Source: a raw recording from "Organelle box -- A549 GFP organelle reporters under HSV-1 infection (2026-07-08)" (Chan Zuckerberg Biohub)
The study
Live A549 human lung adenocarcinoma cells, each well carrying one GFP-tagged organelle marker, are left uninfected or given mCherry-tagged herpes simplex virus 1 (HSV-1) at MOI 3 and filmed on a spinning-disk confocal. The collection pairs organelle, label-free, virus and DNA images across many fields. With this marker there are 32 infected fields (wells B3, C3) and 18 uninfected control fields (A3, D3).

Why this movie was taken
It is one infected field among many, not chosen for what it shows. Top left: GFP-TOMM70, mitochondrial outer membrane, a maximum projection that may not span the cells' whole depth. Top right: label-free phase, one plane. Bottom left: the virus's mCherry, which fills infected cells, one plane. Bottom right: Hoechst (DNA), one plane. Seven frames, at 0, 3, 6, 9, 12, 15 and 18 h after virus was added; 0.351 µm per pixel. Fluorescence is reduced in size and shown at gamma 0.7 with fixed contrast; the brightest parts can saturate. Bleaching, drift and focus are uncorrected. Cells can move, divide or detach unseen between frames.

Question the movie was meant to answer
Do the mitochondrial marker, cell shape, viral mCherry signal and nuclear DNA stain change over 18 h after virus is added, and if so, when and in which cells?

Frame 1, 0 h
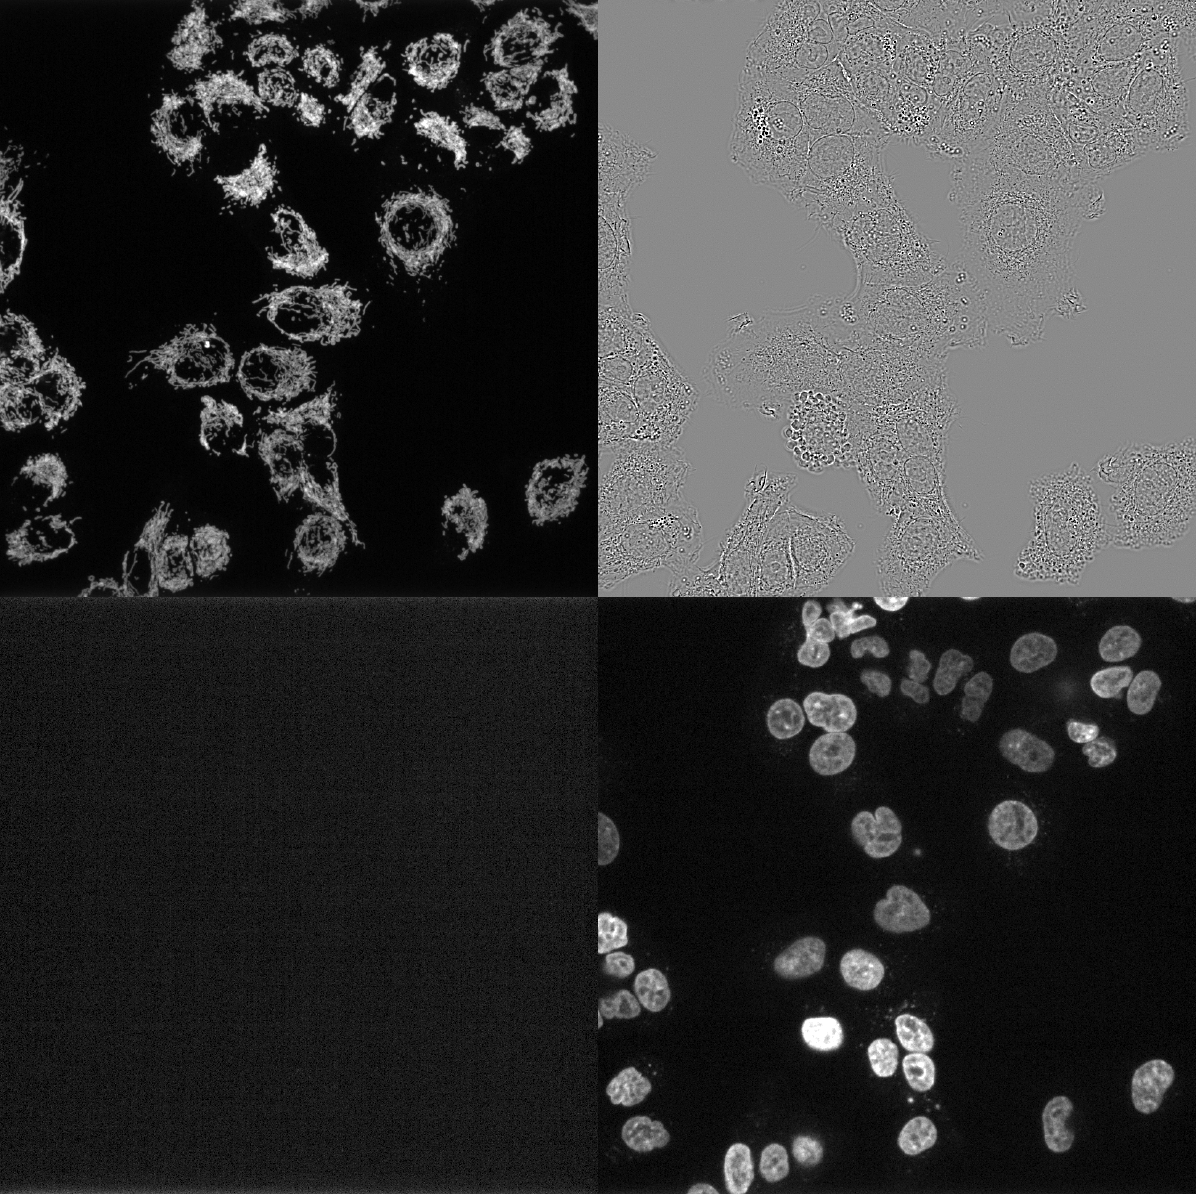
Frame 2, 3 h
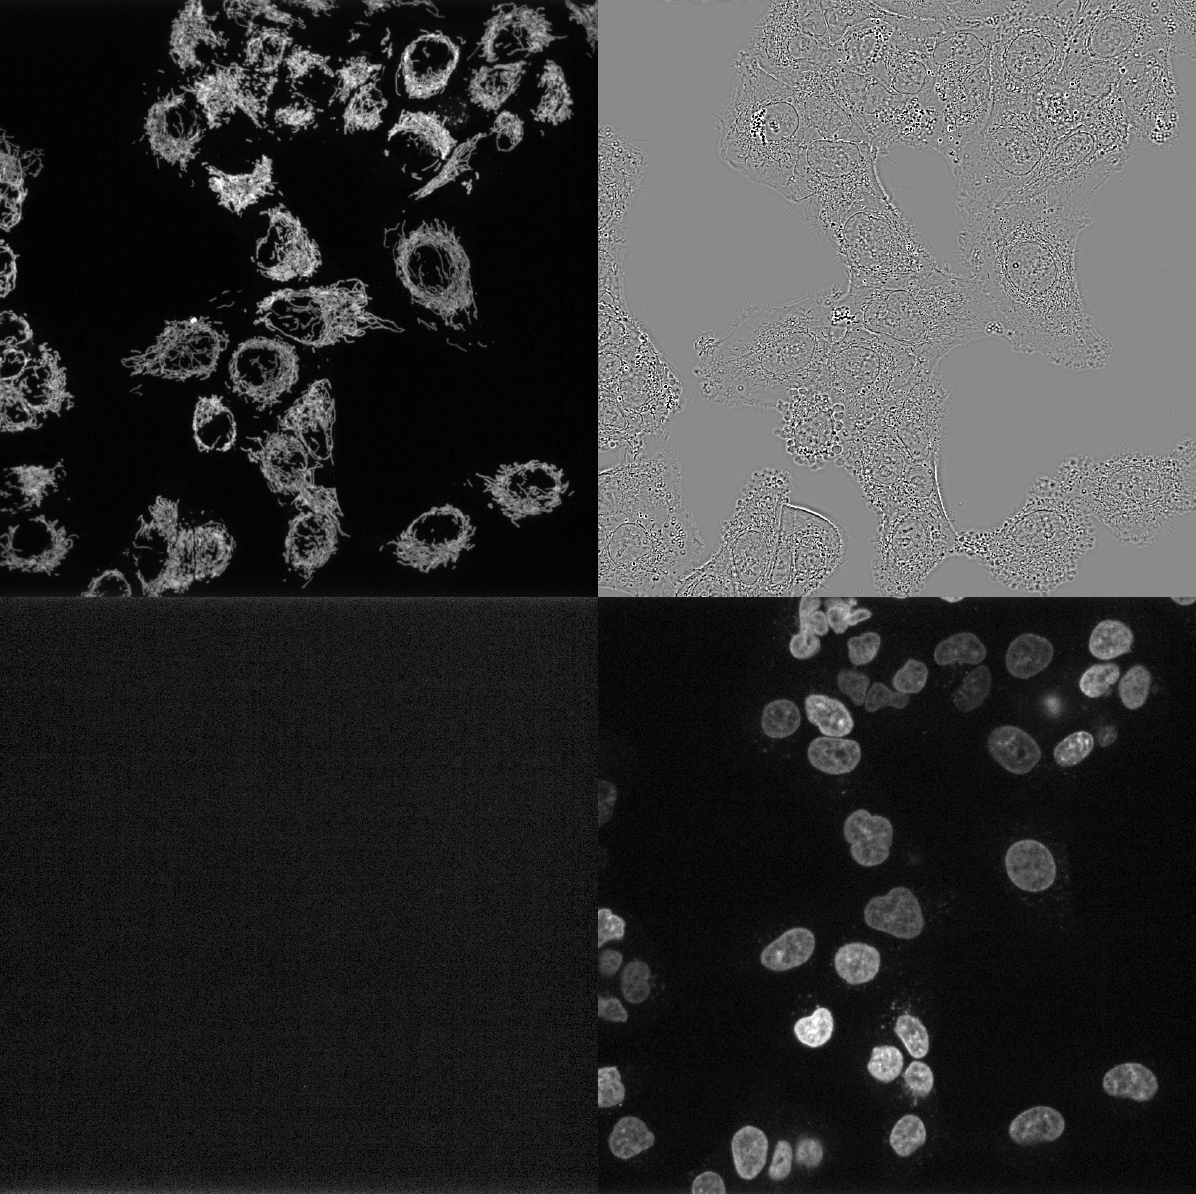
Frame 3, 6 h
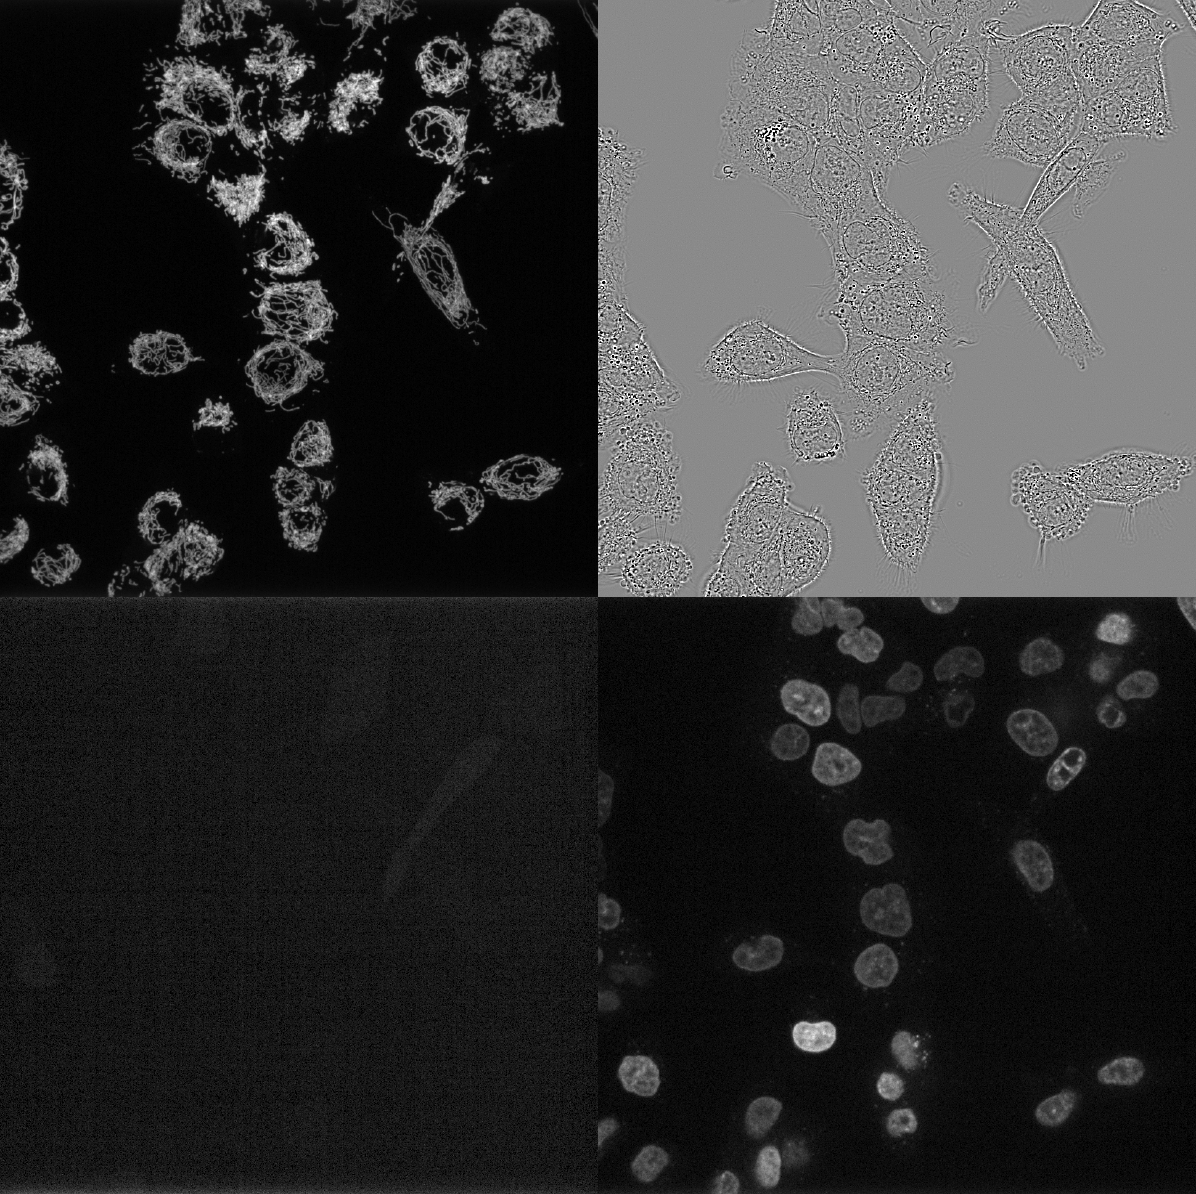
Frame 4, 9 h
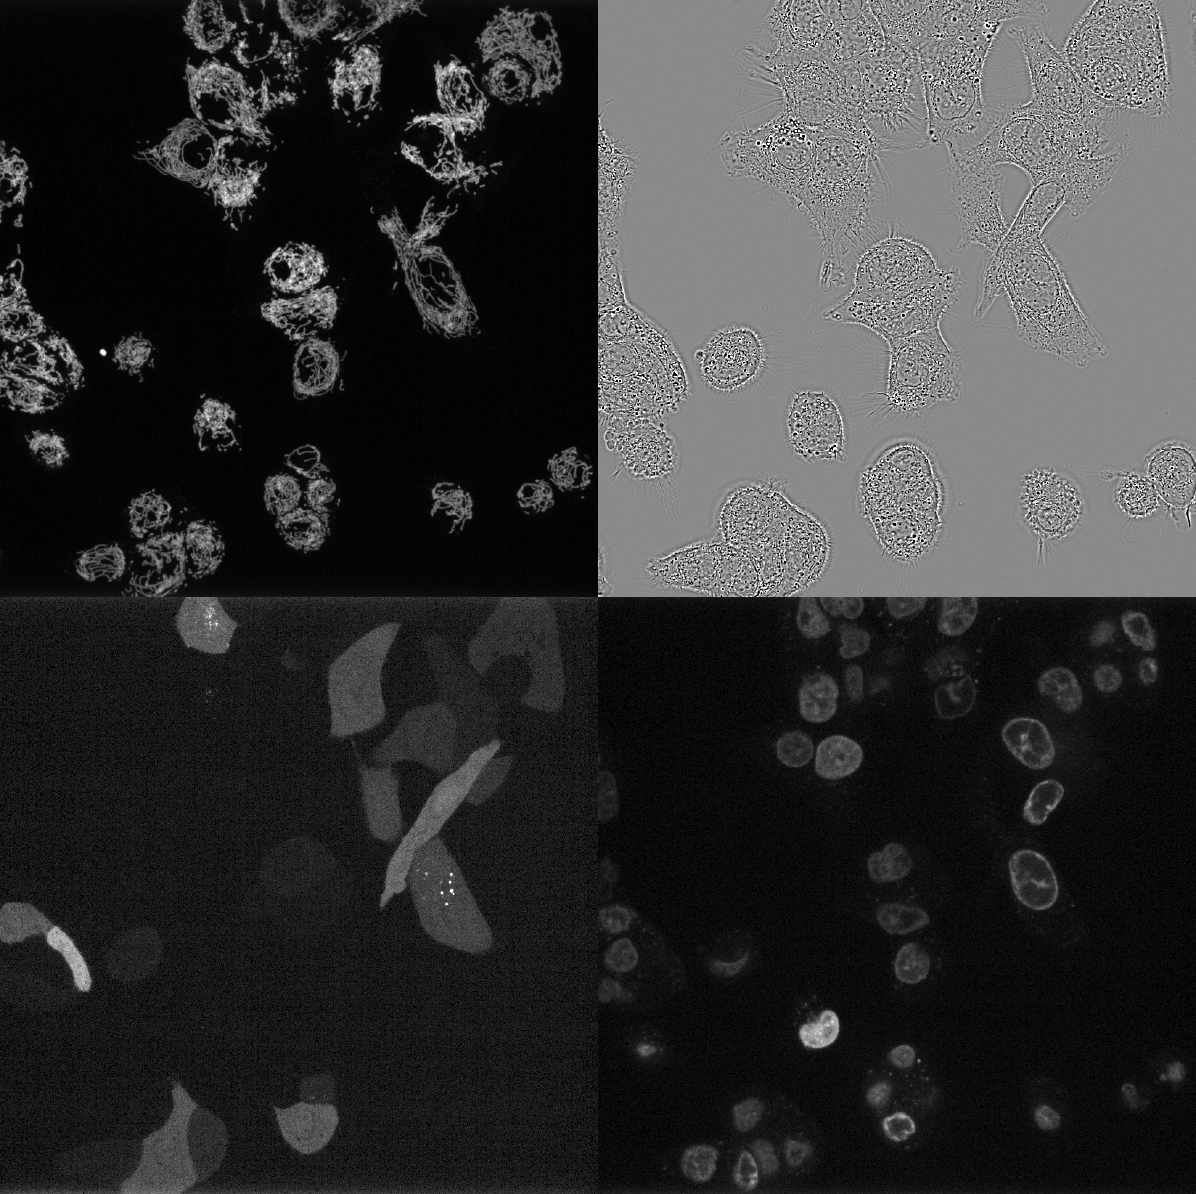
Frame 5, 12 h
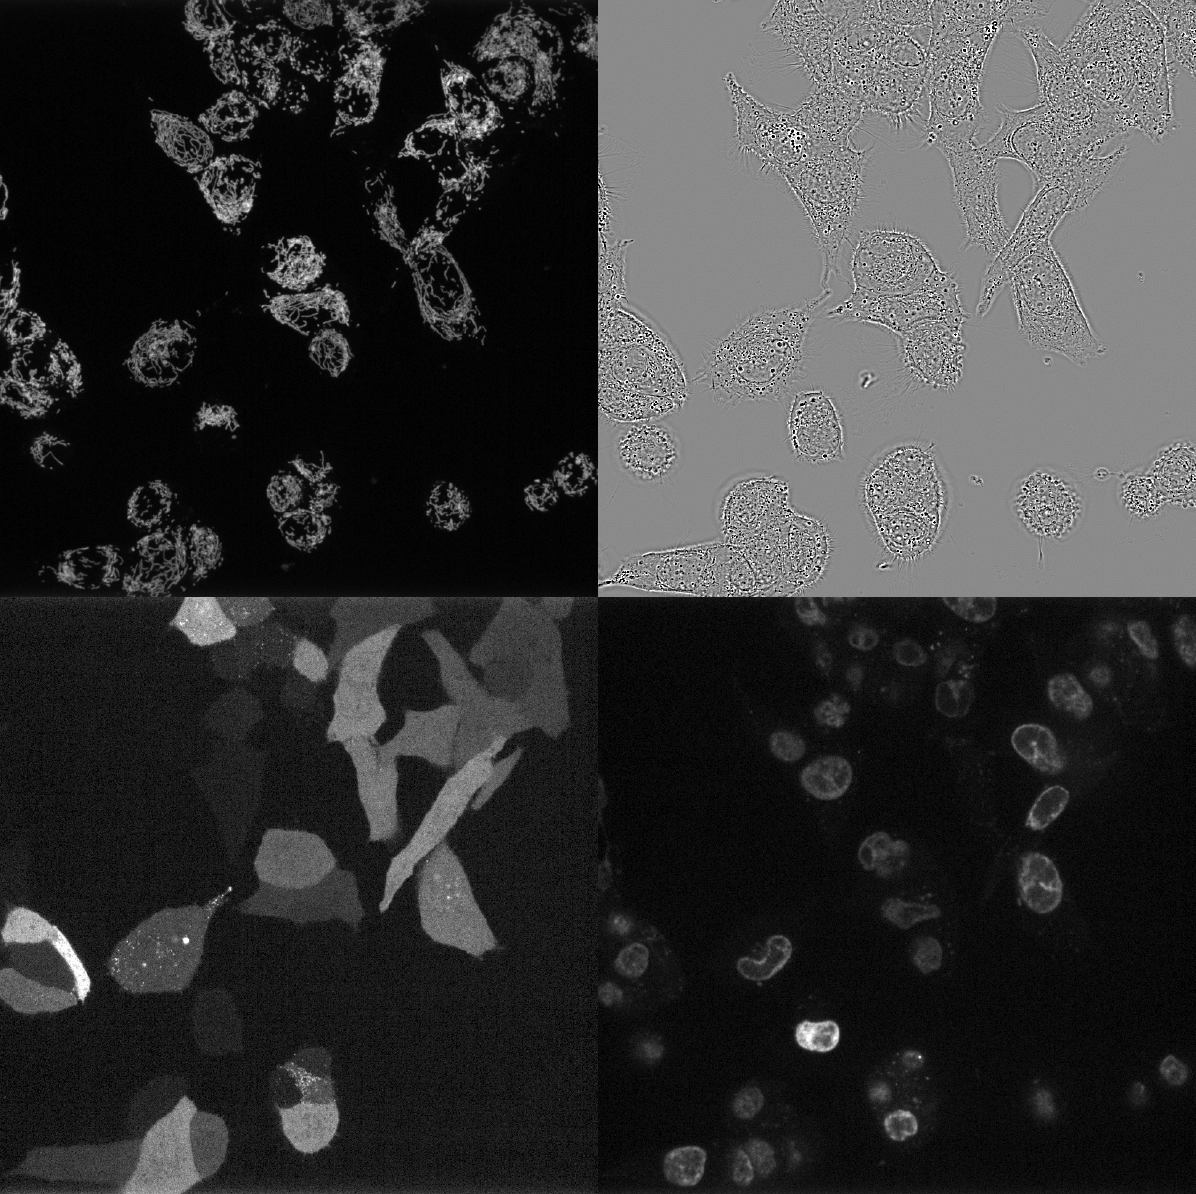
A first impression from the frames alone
Mitochondria lengthen within 3 h of virus addition, before any detectable reporter. Seen: short GFP-TOMM70 rods become longer threads by 3 h while mCherry is at background. The notes record about 13% fewer free ends per length here, 11 and 17% fewer in two other virus-treated fields, and level or slightly rising values in three uninfected fields. Published elongation in infected fibroblasts is at 8 to 12 h, so this is earlier. Inference: a response to entry, tegument proteins, innate sensing or another component of the inoculum, favouring fusion over fission. The sample of fields is small, and maximum projection of spreading cells can mimic lengthening.

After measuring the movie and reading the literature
Mitochondria lengthen soon after herpes virus is added
In three of three filmed fields of human lung cells given herpes simplex virus, the mitochondria looked longer and straighter three hours later, before the virus's red reporter could be seen, while three untreated fields showed no clear change; the cause is untested.

The claim kept is narrow: in 3 of 3 infected fields, and clearly in 0 of 3 control fields, mitochondria appear longer and straighter at 3 h than at 0 h. The tests that would make the virus the cause (virus-free and UV-inactivated inoculum, early filming, 3D stacks, fission and fusion markers) could not be run, so cause and mechanism are open.

Mitochondria constantly fuse and divide, and their length shows which process is ahead. In this field short rods at 0 h are replaced by threads at 3 h, and two fields of the second infected well look alike; two controls viewed change little.

Free ends per traced length fall 9 to 13% across the three infected fields and change under 1% in the three controls. Where single mitochondria resolve, the falls are 16 to 17%, with intervals excluding zero, against 1 to 7% in controls, with intervals including zero; that density band was chosen after a check. Alignment and traced component length agree.

Several results go the other way. The main field is not significant per cell (p 0.44). The strictest tracing loses the effect. Isolated-object length is flat in one infected field and rises in one control. One control leans the same way. The data are maximum projections that may not span the cell, so crossing filaments or flattening could mimic some lengthening. Fine image detail rises in all infected and no control fields, and artificial sharpening alone lowers free ends by 8 to 12%. Against this as the whole cause, one strongly affected field has unchanged ridge sharpness, and adjustment leaves a clear alignment contrast and a modest free-end one. Dimming or strong blur mostly acts in the opposite direction. With two wells per arm, no well-level statistics can be convincing.

Viral mCherry does not rise consistently by 3 h but is up by 6 h in C3. Absence of reporter is not absence of viral gene expression. Free ends drift back by 18 h, completely or in part, but cells are then rounding, so I do not claim a true reversal. The record does not say that controls received virus-free inoculum.

No paper accompanies the data. The nearest opened paper describes elongated mitochondria at 4 h in mouse fibroblasts, with length measured at 8 and 12 h; others show late elongation in human cells, fragmentation or reduced branch length. What remains new is a live, pre-reporter change by 3 h in A549 cells: a modest new case of a known kind.

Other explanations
1. Inoculum or medium effect without virus action, about 20%. For: the record says only 'uninfected' and does not say that controls received virus-free inoculum. Against: nothing direct.
2. Projection, cell shape or sharpness, about 22%. For: a maximum projection can join crossing filaments or reveal more of each when cells flatten; artificial sharpening of 0 h frames lowers ends by 8 to 12%, over half the effect, and blurring 3 h infected frames shrinks the fall to about 8 to 11%; the highest-frequency power rises in 3 of 3 infected fields (0.032 to 0.039, 0.028 to 0.030, 0.032 to 0.039) and falls slightly in 3 of 3 controls, and per-cell fine detail rises more in infected fields. Against: ridge sharpness is flat in C3_11 (0.780 to 0.777), which has a large effect; the contrast remains with these covariates; threads replacing rods are visible in flat, sparse areas. Thinner mitochondria would also look sharper, so sharpness may be result or cause.
3. Bleaching or focus loss, about 3%. Strong blur or dimming mostly raises ends.
4. Chance or field choice, about 5%. Complete separation of 3 against 3 fields gives an exact two-sided p of 0.1, and of 2 against 2 wells 0.33 (my arithmetic).

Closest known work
PMC11045090 (opened): nearest. HSV-1 in mouse fibroblasts; soft X-ray images of suspended cells described as showing elongated mitochondria at 4 hpi and more at 8 hpi; length by SBF-SEM 2.8 and 2.9 µm at 8 and 12 hpi against 2.0 µm. Their 4 hpi counts rose, read as early fragmentation. Same: elongation. Differs: fixed time points, other cells. The first reader's '8 to 12 h' is too strong. Left as new: a live, pre-reporter change by 3 h in A549 cells.
PMC9262197 (opened): U2OS frozen at 9 hpi, mitochondria elongated and branched; branching significant at late stage.
PMC7948757 (opened, passages): human fibroblasts fixed at 3.5 to 9.5 hpi; elongated networks noted with Golgi fragmentation; suggests RLR-driven elongation.
PMC8609356 (opened, passages): THP-1 cells, fragmentation instead; cites UL12.5-linked hyperfusion in a mouse model.
PMC13585023 (opened, passages): fibroblasts, shorter network branches at 16 hpi, OPA1 cleavage from 6 h; UV-inactivated virus did not cause its molecular changes at 14 h.
PMC11369692 (opened, passages): live mouse fibroblasts imaged from 3 to 6 hpi on, calcium and ROS; no length change in the passages read.
PMC13336329 (not opened, abstract only): stress-induced hyperfusion, a candidate route.

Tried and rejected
Measurements that went against the reading: threshold 0.6 shows no contrast. Longest unbranched segments barely change (90th percentile 12 to 12, 12 to 13, 12 to 13 px; controls 12 to 11, 12 to 12, 12 to 12). Isolated-object mean length rises in B3_1 (7.4 to 9.0 px) and C3_0 (7.9 to 8.6), is flat in C3_11 (7.8 to 7.9), falls in A3_8 and D3_7, and rises in control D3_1 (6.8 to 7.3). In the sparsest density band C3_11 shows no fall at thresholds 0.15 and 0.2 (+2%); in the two densest bands results are mixed, including +20% in B3_1 at threshold 0.15; control D3_1 falls 4 to 11% in the resolvable band. Main field not significant per cell for either measure. Fine detail rises in infected fields only.
The first per-cell script failed and was fixed; a check was a failed empty call. Cells were not tracked, so lengthening was not tied to later mCherry. The apparent late return is confounded by infected cells shrinking and rounding.

